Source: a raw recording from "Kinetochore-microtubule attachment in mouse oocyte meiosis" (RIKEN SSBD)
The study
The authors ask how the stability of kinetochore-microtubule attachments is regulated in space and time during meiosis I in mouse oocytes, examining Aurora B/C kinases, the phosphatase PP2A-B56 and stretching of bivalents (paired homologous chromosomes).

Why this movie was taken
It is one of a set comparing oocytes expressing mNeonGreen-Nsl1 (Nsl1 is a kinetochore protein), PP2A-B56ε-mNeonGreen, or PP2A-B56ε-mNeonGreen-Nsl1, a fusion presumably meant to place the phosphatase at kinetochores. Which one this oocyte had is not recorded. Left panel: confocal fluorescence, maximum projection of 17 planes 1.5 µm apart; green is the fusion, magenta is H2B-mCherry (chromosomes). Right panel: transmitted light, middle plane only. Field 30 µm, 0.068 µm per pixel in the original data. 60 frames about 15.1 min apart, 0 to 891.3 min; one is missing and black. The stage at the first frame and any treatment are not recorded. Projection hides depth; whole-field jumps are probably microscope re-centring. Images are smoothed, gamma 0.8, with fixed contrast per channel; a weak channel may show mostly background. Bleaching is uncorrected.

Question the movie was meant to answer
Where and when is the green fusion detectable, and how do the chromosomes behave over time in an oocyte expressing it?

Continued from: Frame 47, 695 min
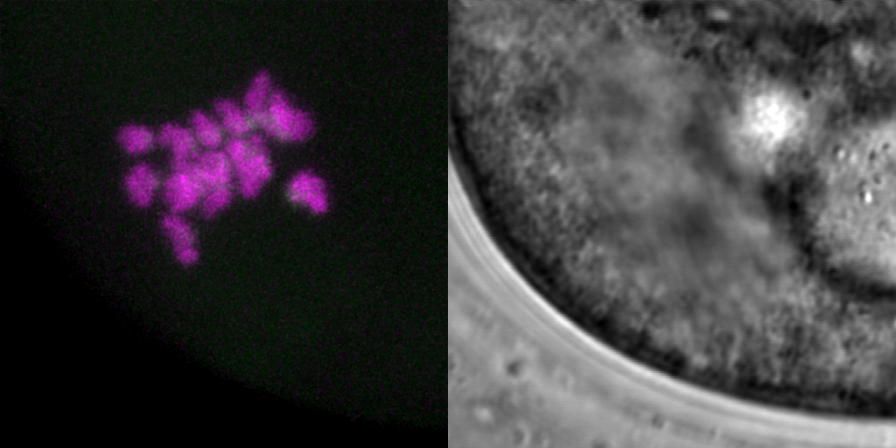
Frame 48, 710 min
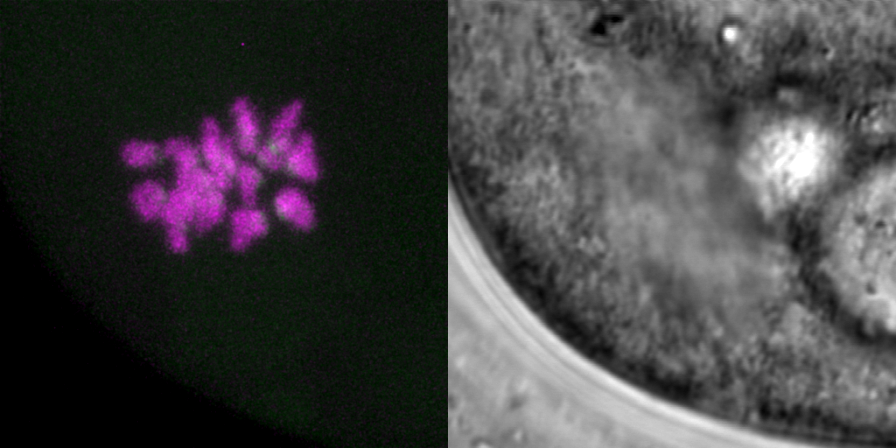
The dyads have regrouped into a single rounded array, most simply the plate tilting back toward a face-on view while some stragglers are drawn in. The two rows of 695 min have merged. The array has shortened from about 13 to 10 µm in one direction while staying about 13 to 14 µm in the other, and the drawn-out body projecting from one side is now close to the group. The formerly lone chromosome remains separate at the edge, with a small gap, so alignment is still incomplete.

Along one side, several chromosomes point outward like spokes, and their fusion foci lie near the inner ends. This recalls the 514 min rosette: kinetochores are probably held inward by microtubules, with arms pushed out. The merging further weakens early anaphase as an explanation for the rows. Fading of streaks in the granule-poor zone also fits a turned spindle, though focus may contribute. The fusion forms about 40 foci, roughly two per dyad, so sister kinetochores may be partly resolved in this view, although overlap makes that count approximate.

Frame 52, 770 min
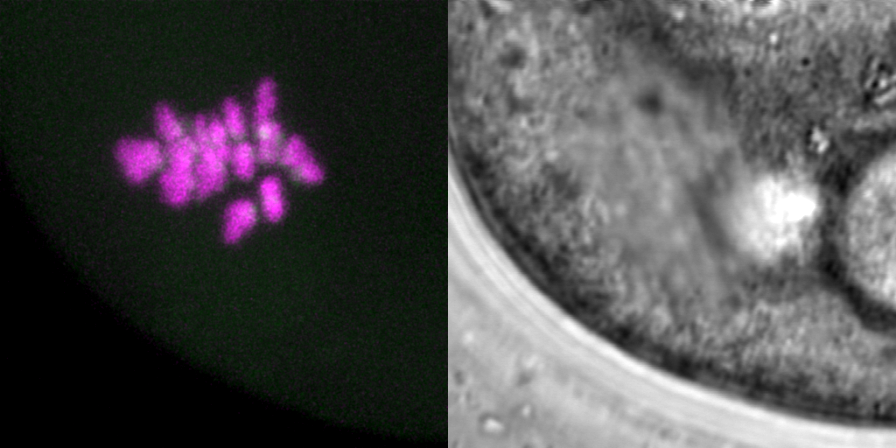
The dyads are congressing again, still without gathering them all into one plate. By 725 min the rounded array had sorted into roughly parallel rows, with most long axes along the presumed spindle axis. It loosened at 740 min, then the main band narrowed from about 9 to 7 µm by 770 min while staying about 14 µm long. That narrowing left two adjacent chromosomes behind on one face, so their attachments are probably less balanced, although a plate turning toward edge-on could also expose them. Both carry fusion foci on the side facing the band. Streaks returning along the same axis in the granule-poor zone fit either reading.

One drawn-out chromosome has kept pointing off the opposite face since 725 min, with the brightest fusion focus at its inner end, where another body meets it. Centromeres held inward with arms trailing outward would look like this in a dyad. No two sets separate, so this interval shows no anaphase II.

The fusion marks most chromosomes, and its signal over the group has risen further above the cytoplasm, although crowding and blur now merge many foci.

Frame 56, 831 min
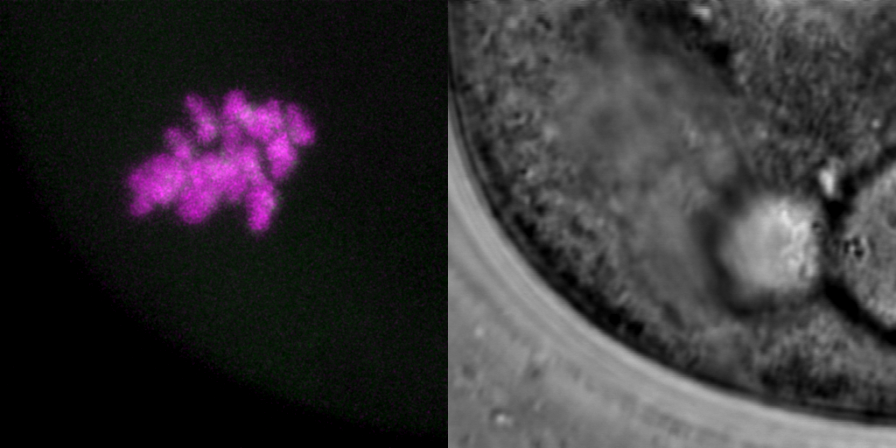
The dyads drew in their stragglers without settling into a flat plate. Of the two left behind on one face at 770 min, the nearer had almost rejoined by 786 min; by 801 min one had merged with the group and the other lay at its edge. In the same step the array opened to about 12 by 12 µm, and a chromosome appeared apart on the opposite face. It came back toward the group by 816 min, and by 831 min the array had closed to about 12 by 9.5 µm, with overlapping clumps and one chromosome still projecting.

Microtubules probably recaptured some chromosomes, but the plate turning toward face-on and back would also open and close it. Faded streaks in the granule-poor zone fit that turning. No two sets separate, as expected of an unfertilised oocyte in metaphase II arrest. In other mouse oocytes, though, chromosomes keep stable positions at metaphase II (PMC6680117), so repeated excursions here, if not just rotation, suggest attachments that are not fully stable.

The fusion marks kinetochores across the array, including separate foci on projecting chromosomes; its brightness has levelled off since about 770 min.

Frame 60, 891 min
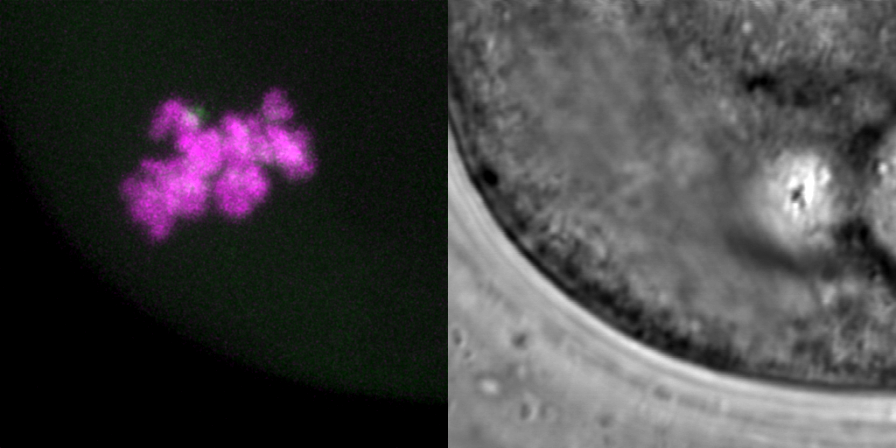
The dyads again drew in stragglers but end the recording without a settled plate, so congression and alignment in meiosis II remain imperfect. At 846 min one chromosome lay apart on each face of the main band. By 861 min both had apparently rejoined, and the group was a rounded array about 11 by 10 µm with arms projecting along one side. It changed little by 876 min, then became a slanting band about 13 µm long, with a hooked chromosome off one face. Microtubules probably keep recapturing chromosomes, though spindle tilt could produce much of this; blurring in the last frame probably adds to the clumping.

The fusion covers the middle of the group in merged foci, with its sharpest one beside the hooked chromosome where it meets the group, after a similar focus nearby at 876 min. This is probably an inward-facing kinetochore, but a local aggregate is possible. Signal over the group has held steady since about 770 min. No separating sets appear, as expected in metaphase II arrest; the construct remains unknown.

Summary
Meiotic chromosomes are positioned by microtubules pulling on kinetochores; balanced pull toward both poles aligns them, and in meiosis I it stretches the bivalents. The oocyte began with an intact germinal vesicle, which broke down within one 15 min interval, and bivalents were individualised by about 76 min. They spread, formed a belt by 151 min, and congressed incompletely. By 211–227 min central bivalents were stretched in parallel while others stayed compact and off the plate; by 347 min stretching was widespread.

Anaphase I fell between 347 and 363 min. H2B signal in the oocyte halved, the kept bodies carried a focus at one leading end, and a fusion band about 15 µm long lay between them and H2B outside the margin. It compacted to about 6 µm by 378 min, as a central spindle becoming a midbody would. The set clumped (393–423 min), dispersed as about 20 dyads by 468 min and formed a rosette by 514 min. From 619 min it repeatedly approached a metaphase II plate, best at 634–650 min, then partly lost it. Spindle turning probably accounts for part of this. No anaphase II occurred by 891 min.

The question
Largely answered. At 0 min there were no foci, only a very weak cytoplasmic signal. Foci first appeared at 45–76 min, numbered about 22–30 by 121 min and about 35–46 during most of 166–332 min, near the 40 homologous kinetochores expected, with two at opposite ends of many bivalents. They faded at anaphase and telophase (2–7 foci, 363–438 min), when the fusion instead concentrated at the presumed central spindle and midbody. They returned from 453 min as one terminal focus per dyad, at inner ends in the rosette and along the plate's middle later. Signal over the chromosomes then rose, levelling off from about 770 min, although crowding and blur contribute.

Chromosome behaviour: uneven stretching, anaphase I about 5.5 h after germinal vesicle breakdown, then fluctuating alignment in meiosis II. The construct is unrecorded and there is no untreated control, so none of this can be attributed to PP2A-B56.

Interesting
1. The fusion made an intense central spindle band at anaphase I. Two other oocytes of this set show one between their separating sets; a third shows none so obvious. PP2A-B56 acts with KIF4A at the somatic central spindle (PMC7108865), so the band may betray a PP2A-containing construct. Moderate confidence in the structure, low in the construct. Test by imaging each known construct with labelled microtubules.

2. The two oocytes with the band entered anaphase I about 5.2–5.4 h after germinal vesicle breakdown, this one about 5.5–5.8 h, and the one without it about 7.7 h. Kinetochore phosphatase might shorten the checkpoint delay. Low confidence, with four oocytes and unknown constructs. Test by timing many oocytes per construct with a checkpoint marker such as Mad2.

3. Dyads left and rejoined the late plate (665, 770, 801, 846 min), whereas metaphase II chromosomes elsewhere hold stable positions (PMC6680117). This suggests unstable attachments. Low to moderate confidence, because rotation could mimic it. Test by labelling spindle poles, tracking chromosomes relative to the spindle axis, and comparing uninjected controls.

